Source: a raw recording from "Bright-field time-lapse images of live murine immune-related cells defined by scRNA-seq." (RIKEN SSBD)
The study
The depositors filmed single live mouse cells in bright field, then isolated each with an automated cell picker and assigned its type by single-cell RNA sequencing. One set covers three cell lines (T cell, leukemia, hematopoietic progenitor), the other primary blood mononuclear cells.

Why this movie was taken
It is one recording of many in a collection pairing live-cell images with sequencing-defined types; nobody chose it for what it shows, and it may be uneventful. It follows one cell of the T cell line, imaged in a mixture of the three lines (inferred from the file name). No treatment or control is recorded; medium, temperature and substrate are unknown. Greyscale transmitted light, Nikon Ti2-E, 20x objective, one focal plane, no reporter: brightness is optical contrast and depends on focus. 30 frames, 1 min apart, 0 to 29 min. The field is a 32 x 32 µm crop, apparently re-centred on the cell in each frame, so travel across the dish cannot be read. Frames were enlarged 4x from 100 x 100 px (0.08 µm per pixel as shown) with fixed contrast; none dropped or averaged.

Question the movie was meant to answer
What do the cell's outline, size and internal bright-field texture look like over 29 min, and do they change?

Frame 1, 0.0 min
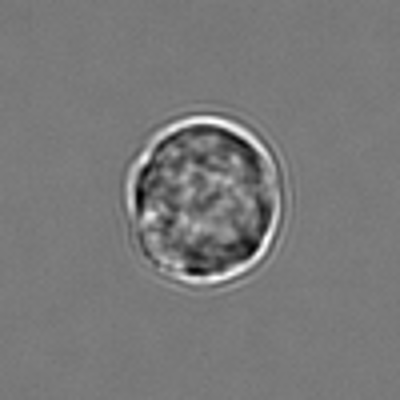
The system is a single cell of a mouse T cell line, a proliferating lymphoid cell usually grown in suspension. In such cells a large nucleus typically fills most of the volume, leaving a thin shell of cytoplasm for mitochondria, other organelles and vesicles. Beneath the plasma membrane, an actomyosin cortex pulls the surface towards a sphere. Where that cortex weakens or contracts unevenly, lymphocytes can bulge, ruffle or polarise into a crawling shape with a rear uropod. The recording asks how stable outline, size and internal texture are over half an hour, before sequencing assigns the cell's identity.

At the start the cell is rounded and unpolarised, about 12 by 13 µm including its bright rim, large enough for a cycling lymphoblast-like cell. Its sharp, nearly continuous edge suggests an intact membrane under cortical tension, though bright field cannot prove viability. One flank bulges slightly beyond a shallow notch, and the edge just below it is weaker and more granular, so the cortex there is probably less uniform; a small protrusion or clustered organelles could explain this. The mottled interior mixes chromatin and cytoplasmic organelles in projection, and no nuclear boundary can be traced with confidence. I see no cleavage furrow, extended pseudopod or apoptotic fragmentation.

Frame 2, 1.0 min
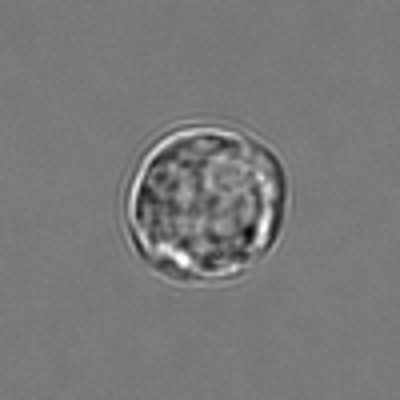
The cell's margin changes its appearance within a minute, but its outline hardly bulges. Along the flank opposite the original bulge, a dark crescent up to about 2 µm deep now lies outside a bright inner boundary, and a smaller one sits where the edge was weak and granular at the start. Across both, the outline stays nearly circular, about 12.5 by 13 µm, with at most a slight shoulder, so neither is a clear protrusion. The original bulge and notch are no longer distinct.

Smooth, organelle-poor crescents can be blebs, where cortical pressure drives cytosol under membrane that has come loose from actin; broad actin-driven ruffles look similar. Yet the same dark-outside, bright-inside margin surrounds smooth, round cells of this line that show no bleb, probably where the margin lies at another height relative to the focal plane. Here about 40% of the perimeter has switched to that look, so tilt, rolling or a focus shift is at least as likely as blebbing. The cell has also shortened by 1 to 1.5 µm along its longer axis, which the same optical change could exaggerate, so neither volume loss nor organelle movement can be inferred.

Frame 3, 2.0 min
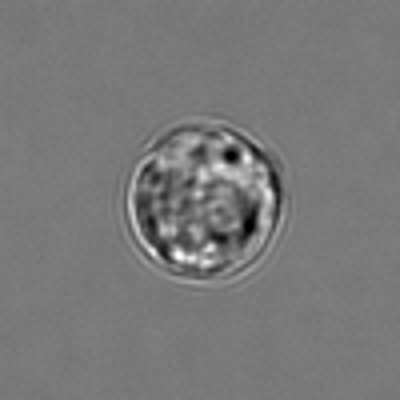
The cell keeps a nearly circular outline while the appearance of its margin shifts again within a minute. The large flank crescent has thinned and its slight shoulder has smoothed away, and the smaller one has lost its sharp inner boundary. A new broad, pale margin with a dark outer edge now occupies the adjoining, previously smooth side, ending in a small step where the bright rim breaks off. If these are blebs, such turnover is expected, because actin and myosin rebuild under detached membrane and pull it back while pressure frees membrane elsewhere. However, nearly half the perimeter now has the dark outer edge, without a matching protrusion, so tilt, rolling or a focus shift explains the pattern at least as well. Overall diameter stays near 12.5 µm, so there is no evidence of swelling or shrinkage.

Near this margin, a compact, round dark body about 1 µm across is now prominent, probably a vesicle or lipid droplet. The whole interior has changed contrast, so it more likely came into focus or rotated into view than formed anew. The nucleus still cannot be outlined confidently.

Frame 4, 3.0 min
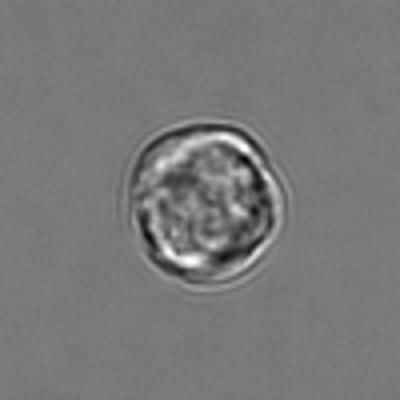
The cell's pale margin now runs farther around its edge, but this is probably more a change of focal level than one spreading bleb. A smooth crescent up to about 2 µm deep, with a bright inner boundary, extends past the step where it ended a minute ago, and a second one lies on the far side of the cell. In all, about two thirds of the perimeter now has a dark outer edge, on opposite sides at once, as in smooth, unblebbed cells of this line when their margin has that contrast. Membrane peeling from the cortex could still contribute. In cytotoxic T cells made to bleb by depleting Arp3, though, blebs average about 3 µm across, expand in about 19 s and retract in about 32 s (PMC7028084), so a feature seen a minute later need not be the same one.

One side meets in a blunt corner beside a shallow indentation, so tension around the edge is probably uneven. Diameter still stays near 12.5 µm, without swelling.

The granular contents now look like a rounded mass about 9 to 10 µm across, perhaps nucleus plus surrounding organelles, but its bright margin cannot be called the nuclear envelope. The round dark body is no longer identifiable; with the whole texture changed, rotation or defocus is likelier than its dissolution.

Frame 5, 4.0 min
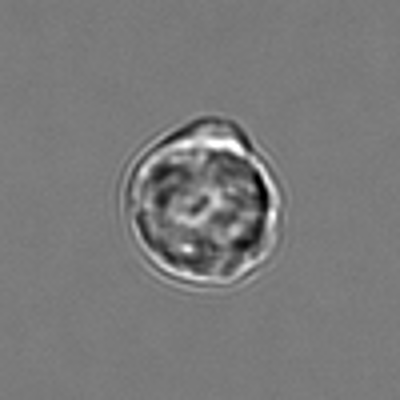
The cell now pushes out a peaked cap, the first clear protrusion in its outline since the start. The pale crescent along the adjoining flank has narrowed, and granular contents again appear close to the edge there. Next to it, the cap rises about 2 µm above a bright base some 6 to 7 µm wide and meets the neighbouring edge at a sharp shoulder. This fits a bleb, with pressure pushing membrane outward over a limited stretch of weakened cortex. The tapered shape and faint texture inside also suit an actin-driven protrusion, and one cap does not establish polarisation or crawling.

The cell is about half a micrometre longer along the cap's axis, with little change in width, so local redistribution of cytoplasm explains this better than swelling. Granular contents now reach close to the edge outside the cap, weakening any reading of their earlier margin as a nuclear boundary. A central dark rod, a little under 2 µm long, is new, but probably reflects focus or rotation.

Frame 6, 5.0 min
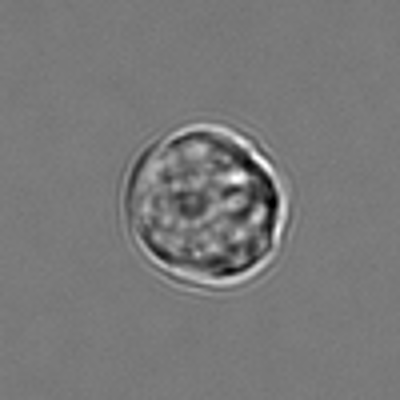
The cell has pulled in its peaked cap within a minute: the shoulder and bright base are gone, and granular contents now lie close beneath a smoothly curved, continuous edge there. Retraction at this speed fits a bleb, since in other cells actin and myosin reassemble under the detached membrane and draw it back over a minute or two. A short-lived ruffle, or the cap rolling out of view, could look the same. Either way, the cap did not develop into a sustained leading edge.

The cell is about half a micrometre shorter along the cap's axis and about as much wider across it, so it has rounded up rather than lost volume. Its surface is still uneven: one flank keeps a smooth, poorly granular margin starting at a small step, perhaps a shallow remnant or new bulge, and the opposite side has a slight notch.

A diffuse dark patch about 2 µm across replaces the central rod. It could be a nucleolus, but with the whole texture altered, focus or rotation may account for it.

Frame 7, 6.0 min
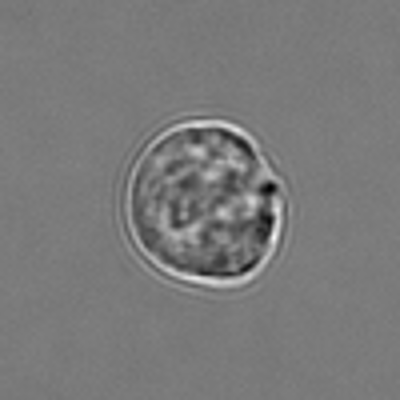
The cell keeps most of its surface smooth while disturbance of the edge becomes confined to one short stretch. The flank that had a smooth, poorly granular margin now has an even, continuous bright edge with contents close beneath it, and its step is gone. A shallow bulge drawn in as tension evened out would fit, but the outline there moved by no more than about 0.2 µm, so a change of focal level could produce most of this.

On the opposite flank, the bright edge is interrupted for about 4 µm by a low, oblique bulge with a pale interior. A very dark body, 1 to 1.5 µm across, sits at its base. The bulge could be a small bleb where the cortex is locally weak, or a short ruffle or fold. The body is probably a vesicle, lipid droplet or strongly refracting membrane fold; its identity with the body seen at 2 min cannot be established.

Overall size has barely changed. The central dark patch has lost its compact form, weakening the nucleolus reading, though focus or rotation could still explain this.

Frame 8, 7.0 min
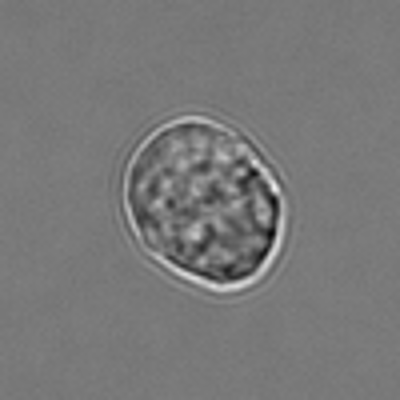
The cell has largely pulled in the low oblique bulge, but its cortex is still not evenly tensed. Where the bulge and its dark base interrupted the edge, the contour now runs almost straight. A bright line about 4 µm long lies along it, with a short, poorly defined stretch of rim beside it. A small bleb drawn back as actin and myosin rebuilt beneath its membrane would fit this one-minute reversal, as would a collapsing ruffle or a fold turning out of view. The bright line could be membrane folded or seen obliquely.

The opposite flank has also flattened and meets the next side at a blunt corner. The cell is now a slightly longer oval, by roughly half to one micrometre, with little change in width. Uneven cortical contraction could produce this, but so could rolling, and it does not establish polarisation or swelling.

The very dark body is gone from the edge; a smaller dark spot lies just inside, but its identity is uncertain. Its rapid loss favours a transient fold or refocusing over a stable droplet.

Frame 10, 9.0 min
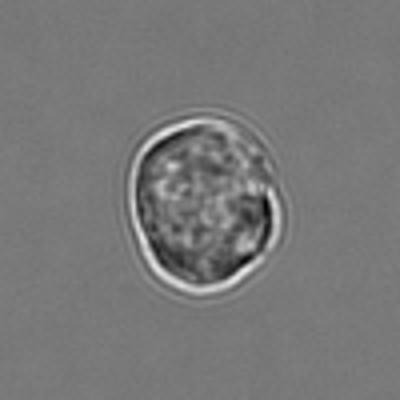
The cell pushed out the flank that had just flattened, but only by 9 min. At 8 min the edge had already lost its bright rim along nearly half the cell, leaving a pale margin up to about 2 µm deep, yet the outline there had not moved outward and the rim opposite had thickened. Tilt or refocusing therefore explains this wide fading better than membrane peeling from the cortex along the whole arc.

By 9 min the far part has a strong rim again with contents close beneath it. On the flank that had flattened, the edge has advanced by about half a micrometre, and a weak-rimmed cap about 6 µm long and 1 to 1.5 µm deep ends where the bright rim begins abruptly. This could be a shallow bleb over weakened cortex, and return of a bulge to the flank disturbed at 6 min suggests a locally weak cortex there, unless the cell rolled. Small granules in the cap suggest that cytoplasm has entered it, or overlaps it in projection.

The 7 min flattening was therefore only a pause. The outline remains roughly 12 by 14 µm, similar to 7 min, without evidence of swelling or directed crawling.

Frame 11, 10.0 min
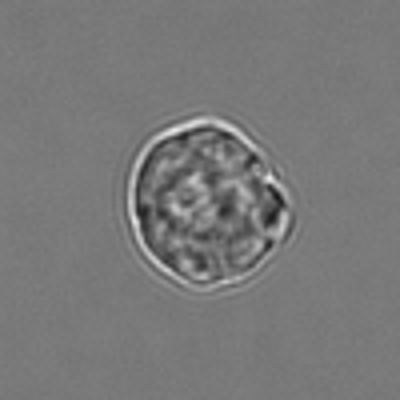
The cell has drawn in the cap left at 9 min, and the neighbouring stretch of surface now bulges instead. Where the cap lay, the edge is nearly straight, with most of its bright rim restored and contents close beneath it, as expected if actin and myosin have rebuilt a tensed cortex there. Just beyond, where the rim was strong a minute ago, a blunt, peaked bulge about 5 µm wide projects roughly 1 µm. Cytosol pushed from the closing cap could have helped raise it, but a short ruffle, fold or rolling would look similar. This shift weakens the earlier suggestion of one persistently weak cortical site.

A strongly dark patch, about 3 by 1.5 µm, fills the bulge, unlike the earlier pale caps. It could be cytoplasm or a fold refracting light differently, so it need not be an organelle.

The cell is slightly wider, at about 13 by 14 µm, mainly because of the bulge. A new ring-like interior texture probably reflects focus or rotation.

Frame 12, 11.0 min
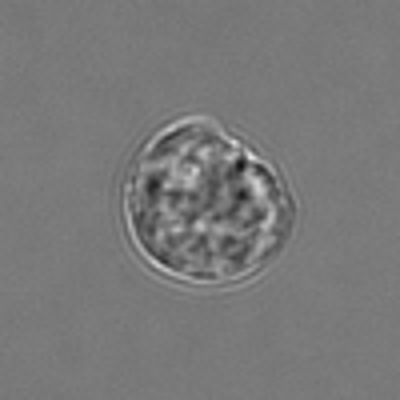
The cell seems to have let its peaked bulge broaden into a shallow cap, while the stretch of surface beside it stays drawn in. A pale margin up to about 2 µm deep, with a weak outer rim and a bright, irregular inner boundary, now follows roughly 9 to 10 µm of that flank. If this is a bleb, membrane has probably peeled from the neighbouring cortex as cytosol moved along beneath it. The outline there has advanced by only a tenth to a few tenths of a micrometre, however, and the rim has faded around most of the cell, so refocusing probably exaggerates the cap.

The stretch that closed by 10 min is now slightly concave, and a second, smaller pale shoulder rises on its other side. Recently rebuilt actomyosin could be contracting there while weaker cortex yields on either side; a fold or rolling could look similar.

The dark patch is no longer recognisable, favouring a transient optical effect over a stable organelle. Several compact dark spots now appear inside, but their identity is unknown. Overall size, about 13.5 by 12 µm including the bulges, gives no evidence of swelling.

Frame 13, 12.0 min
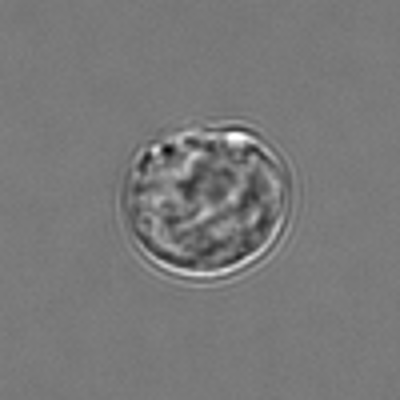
The cell has drawn in both bulges within a minute and become a compact oval. The broad flank cap has shrunk to at most a thin pale margin, with contents close to the edge. The pale shoulder has collapsed into a flattened, beaded stretch of small bright and dark spots. Membrane of a retracting bleb is known to wrinkle as its new cortex contracts (PMC4632591), so this stretch may be wrinkled membrane; small vesicles or a ruffle seen obliquely could look the same.

The concave stretch between them has given way to a smooth, rounded corner with a very bright patch about 2 µm wide. Cytosol returning from the closing bulges may have pushed it out, but a fold or rolling is equally possible.

The cell now measures about 13.5 by 12 µm. It is about 1 µm shorter along one axis, partly because the shoulder is gone; tilt or focus could contribute, so volume loss cannot be inferred. The new curved interior bands do not securely outline a nucleus.

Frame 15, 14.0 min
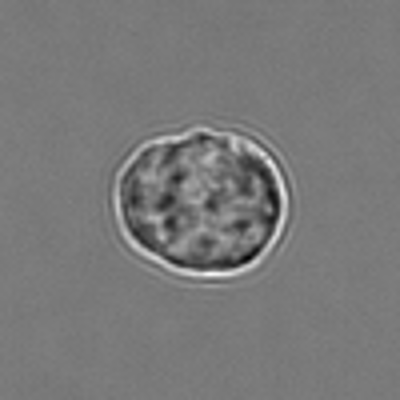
The cell has redrawn its surface into an almost continuous, more even edge, after one more brief round of bulging. At 13 min the beaded stretch had straightened but was still crumpled, while the side just beyond it pushed out into a pale, blunt corner about 4 µm wide. A shallow, organelle-poor margin also lay along the opposite side. By 14 min granular contents lie close beneath both, and the beads have gone. This fits actin and myosin re-forming under loose membrane and taking up its wrinkles, although the stronger rim all round suggests a focus change that may exaggerate the recovery.

Tension is still uneven: a small peak, about 2 to 3 µm wide and half a micrometre high, remains beside the former beaded stretch, perhaps a small bleb or residual fold, and the opposite edge is slightly flattened.

The cell is about 14 by 12 µm, slightly longer without clear swelling. Scattered dark spots now replace the curved bands; they could be chromatin, nucleoli or vesicles, or simply a different focal level.

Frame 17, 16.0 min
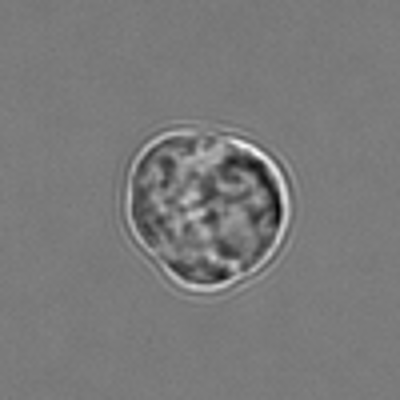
The cell pulled in its small peak and then pushed out a larger, rounded lobe on the opposite side. By 15 min the peak had become a shallow notch, consistent with cortical contraction or a collapsing fold, while the opposite edge, slightly flattened at 14 min, was coming to a blunt point. By 16 min that point is a lobe about 6 to 7 µm wide and 1 to 1.5 µm high, set off by an indentation on either side. Cortical squeezing elsewhere probably drove cytosol there: the cell shortened to about 13 µm along its former long axis and lengthened to about 13 µm across it, so redistribution fits better than swelling.

Dark granular material fills the lobe, unlike the earlier pale caps, so it may be a bleb already invaded by cytoplasm, an actin-supported protrusion or an early uropod. The uneven indentations do not make a convincing cleavage furrow. Where the peak lay, the rim is now interrupted for 2 to 3 µm, perhaps because the cortex is still uneven there. The thicker rim and finer texture at 15 min suggest refocusing, so interior changes remain uninterpretable.

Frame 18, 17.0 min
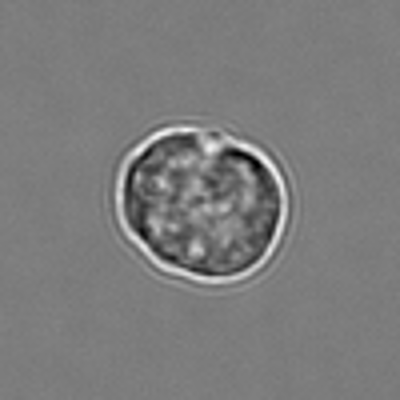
The cell has drawn its rounded lobe back in within a minute and redistributed its contents sideways. A smooth, slightly flattened edge replaces the lobe and its paired indentations, while the adjoining flank has moved out by a little under 1 µm, leaving the cell nearly 14 by 12.5 µm. Cortical contraction probably pushed cytoplasm there, with no clear swelling. So brief a lobe fits a bleb or short-lived protrusion and weakens the early-uropod reading. The rim is thicker all round, so refocusing may exaggerate the smoothing.

The interrupted stretch of edge opposite the lost lobe has persisted but narrowed to about 2 µm. It is now a shallow pit with a compact bright spot inside and a small dark spot outside. The membrane there may be folded or pinched between two tense stretches of cortex, although a small bleb or vesicle could look similar. Because the pit and the dark band beside it have kept their positions, a large roll during this minute is less likely.

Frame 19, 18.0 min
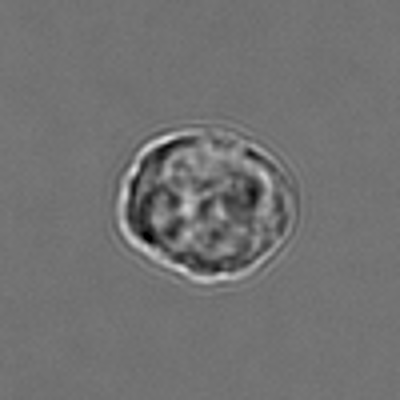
The cell holds its shape while its margin weakens along the flank that moved out at 17 min and the neighbouring pit opens rather than seals. Along about 7 µm of that flank, a margin up to nearly 2 µm deep now separates a faint outer edge from a bright, curved inner boundary. Cytosol could be lifting membrane off the cortex where the earlier squeeze sent the contents, but the outline there has not advanced, so this is at most a very shallow bleb. Tilt or refocusing could produce the pale margin without any bulge. Dark granular patches inside it may be cytoplasm overlapping in projection.

The pit has become a shallow stretch of weak, granular edge about 4 µm wide, without its compact bright spot. A pinched fold relaxing as local tension fell would explain this better than a stable vesicle.

The cell remains about 13.5 by 12.5 µm, without swelling. The rim is thinner all round and the background also darkened slightly in this minute, so imaging conditions changed; this leaves the coarser dark interior patches unassignable to chromatin or nucleoli.

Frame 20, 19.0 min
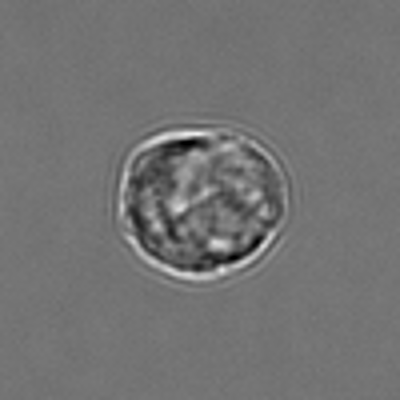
The cell has drawn the pale flank in slightly within a minute. The bright inner boundary is gone, granular contents now reach close to the edge, and the cell is about half a micrometre narrower along that axis, as expected if actin and myosin tightened the cortex beneath loose membrane; a change of focal level could contribute. Recovery is incomplete: the rim there is still faint and ends in a small step, beside a bright spot with a dark arc that may be folded membrane or a vesicle.

The neighbouring weak stretch has narrowed to 2 to 3 µm. Its persistence since 16 min suggests a locally uneven cortex, although rolling prevents certainty. Opposite the retracting flank, a flattened edge has rounded out, and the adjoining rim has thinned and now ends in a notch. Returning cytosol could be loading that side, perhaps starting another shallow bulge.

The cell is about 13.5 by 12.5 µm. A new oblique interior line about 4 µm long, dark with a bright ridge beside it, could be a nuclear fold, but refocusing is equally plausible.

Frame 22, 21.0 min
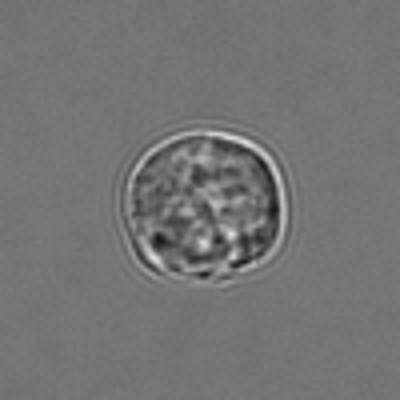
The cell finished evening out one side of its surface while disturbing another. By 20 min the weak stretch that had lasted since 16 min had sealed under a continuous edge, and the notch opposite the retracting flank had smoothed away, so the new bulge suggested there did not develop. The pale flank still had a faint rim and end step, but by 21 min it had a strong rim with contents close beneath, as expected of a restored actomyosin cortex.

The adjoining side came to a blunt point at 20 min and flattened by 21 min, with its rim broken over about 7 µm. A crescent about 1 µm deep lies outside a bright inner boundary at one end, with a dark spot and oblique line beside it. Cytosol displaced by the closing flank may have lifted or folded membrane here, although rolling or a focus change could look similar.

The cell is about 13.5 by 12.5 µm, without clear swelling. The earlier interior line vanished, weakening the nuclear-fold reading. A dark body, possibly a vesicle, lies near the same flank at 20 and 21 min, about 0.9 µm nearer the edge in the second frame, so if it is one body it moved or the cell turned slightly.

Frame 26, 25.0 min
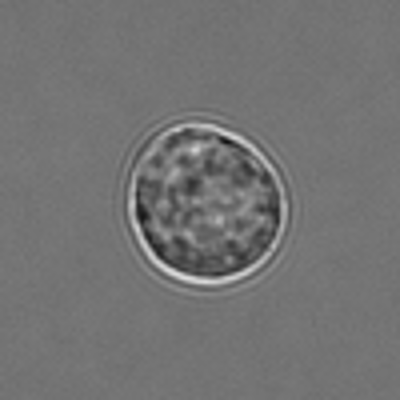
The cell turned the broken edge seen at 21 min into a full bulge, absorbed it, and briefly disturbed the opposite side. At 22 min the broken stretch had a pale, weak margin. By 23 min it was a smooth, strongly rimmed lobe about 9 µm wide, and the cell had lengthened along that axis by about 1 µm while narrowing slightly across it. Cytoplasm was therefore redistributed into the lobe, this time with a sharp rim that makes a mere loss of focus unlikely. A curved dark band about 2 µm inside the lobe's edge could be the old cortex left behind as cytosol lifted the membrane, or simply the edge of the granular contents.

At 24 min the lobe had merged into a rounded contour, as granular contents filled it. Opposite, a notch with a bright and dark fold about 3 µm long had appeared beside a weak-rimmed flank. By 25 min the fold was gone and the edge was continuous, with one blunt end beside a flattened flank. Actin and myosin probably rebuilt the cortex, although rolling could explain the switch of sides.

The cell remains near 13 by 13.5 µm, without clear swelling. A dark body like that of 20 and 21 min still lay near the same flank at 22 min, now closer to the edge, but cannot be picked out with confidence afterwards.

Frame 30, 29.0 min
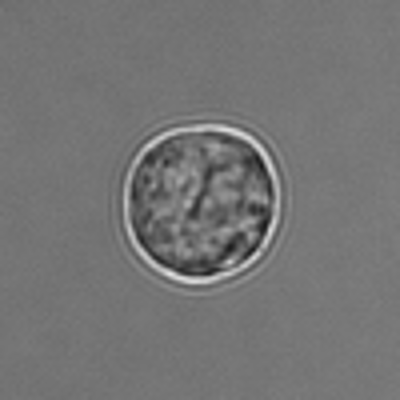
The cell took up one last blunt bulge and ended the recording with a nearly even surface. At 26 min the flattened flank dipped slightly inward while the blunt end beside it became a rounded shoulder, as if cortical contraction squeezed cytoplasm sideways. By 27 min the dip and shoulder had merged into a rounded contour, and by 28 min the cell was almost circular, with only a small step in a faint stretch of rim. Actin and myosin probably evened out tension, although rolling could contribute. At 29 min a shallow dent with a bright spot and dark band, perhaps folded membrane, shows that remodelling has not stopped.

A dark, oblique line about 4 µm long appears centrally at 29 min and was absent a minute earlier. A line of similar length at 19 min keeps a nuclear fold possible; the rod at 4 min was less than half as long and may be unrelated. One focal plane cannot settle it.

Over 29 min the outline changed repeatedly while diameter stayed near 12 to 14 µm, without sustained polarisation, division or apoptotic fragmentation. Interior texture was replaced almost entirely from one minute to the next, but focus and rotation prevent assigning this to organelles.

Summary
This cell of a mouse T cell line behaves like a pressurised sac held round by a contractile actomyosin cortex. Uneven cortical tension, perhaps with local detachment, probably lets cytosol push the surface outward before a tightened or rebuilt cortex pulls it back; neither actin nor myosin was labelled. The cell began rounded at 0 min. From 1 to 3 min pale crescents appeared along its edge while the outline stayed nearly circular, so these may be mostly a change of focal level. A peaked cap did project at 4 min and was gone by 5 min. Later the cell lengthened to about 14 µm at 7 min, pushed out a flank by about half a micrometre at 9 min, carried shallow bulges beside a concave stretch at 11 min, raised a granule-filled lobe at 16 min that was lost by 17 min, and formed a lobe about 9 µm wide at 23 min that was absorbed by 24 min. A clear protrusion usually lasted one or two frames, while one weak stretch of edge lasted from 16 to 19 min. By 28 to 29 min the cell was almost circular, with a small dent. It neither polarised for long, divided nor fragmented.

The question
The movie answers the question partly. The outline clearly changes: it is round with a slight bulge at 0 min, peaked at 4 min, a long oval at 7 min, lobed at 16 and 23 min and nearly circular at 29 min. It also calmed, departing from a circle by about 0.3 µm on average up to 21 min and 0.2 µm from 22 min, though the edge was also more evenly in focus then. Size shows no clear trend: diameters stay at about 12 to 14 µm and the projected area is about 135 µm² at both ends; one focal plane cannot measure volume. The interior stays mottled, but its pattern is replaced within a minute, whereas two other cells of this line often keep recognisable texture or dark bodies for minutes. Rim contrast varies as well, so focus and rotation cannot be separated from organelle or chromatin movement. Of three other cells of the line recorded the same way, one stayed nearly circular and one changed shape about as much, so such behaviour varies within the line.

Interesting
1. The bulges do not look like classic blebs. A leukemia cell recorded in the same kind of mixture pushed out discrete hemispheres, and blebs in T cells depleted of Arp3 average about 3 µm across and last under a minute (PMC7028084). Here the lobes are broad, 6 to 9 µm, so contraction that squeezes the whole cell may matter more than local detachment. Confidence is moderate, because one frame a minute would miss short blebs. Imaging membrane and F-actin every second, with and without myosin II inhibition, would test it.

2. A weak stretch of edge, pitted at 17 min, persisted from 16 to 19 min while nearby surface changed. It could be a lasting cortical defect or a membrane fold. I am moderately sure it persisted, but unsure of its nature. Imaging labelled membrane, actin and ezrin in a tethered cell would distinguish these.

3. A central dark line about 4 µm long appeared at 19 and 29 min, each time without a counterpart a minute before. It could be a nuclear fold that comes into view as the cell turns. Confidence is low, since defocused organelles could look similar and the two may be unrelated. Z-stacks with DNA and lamin labels would test it.

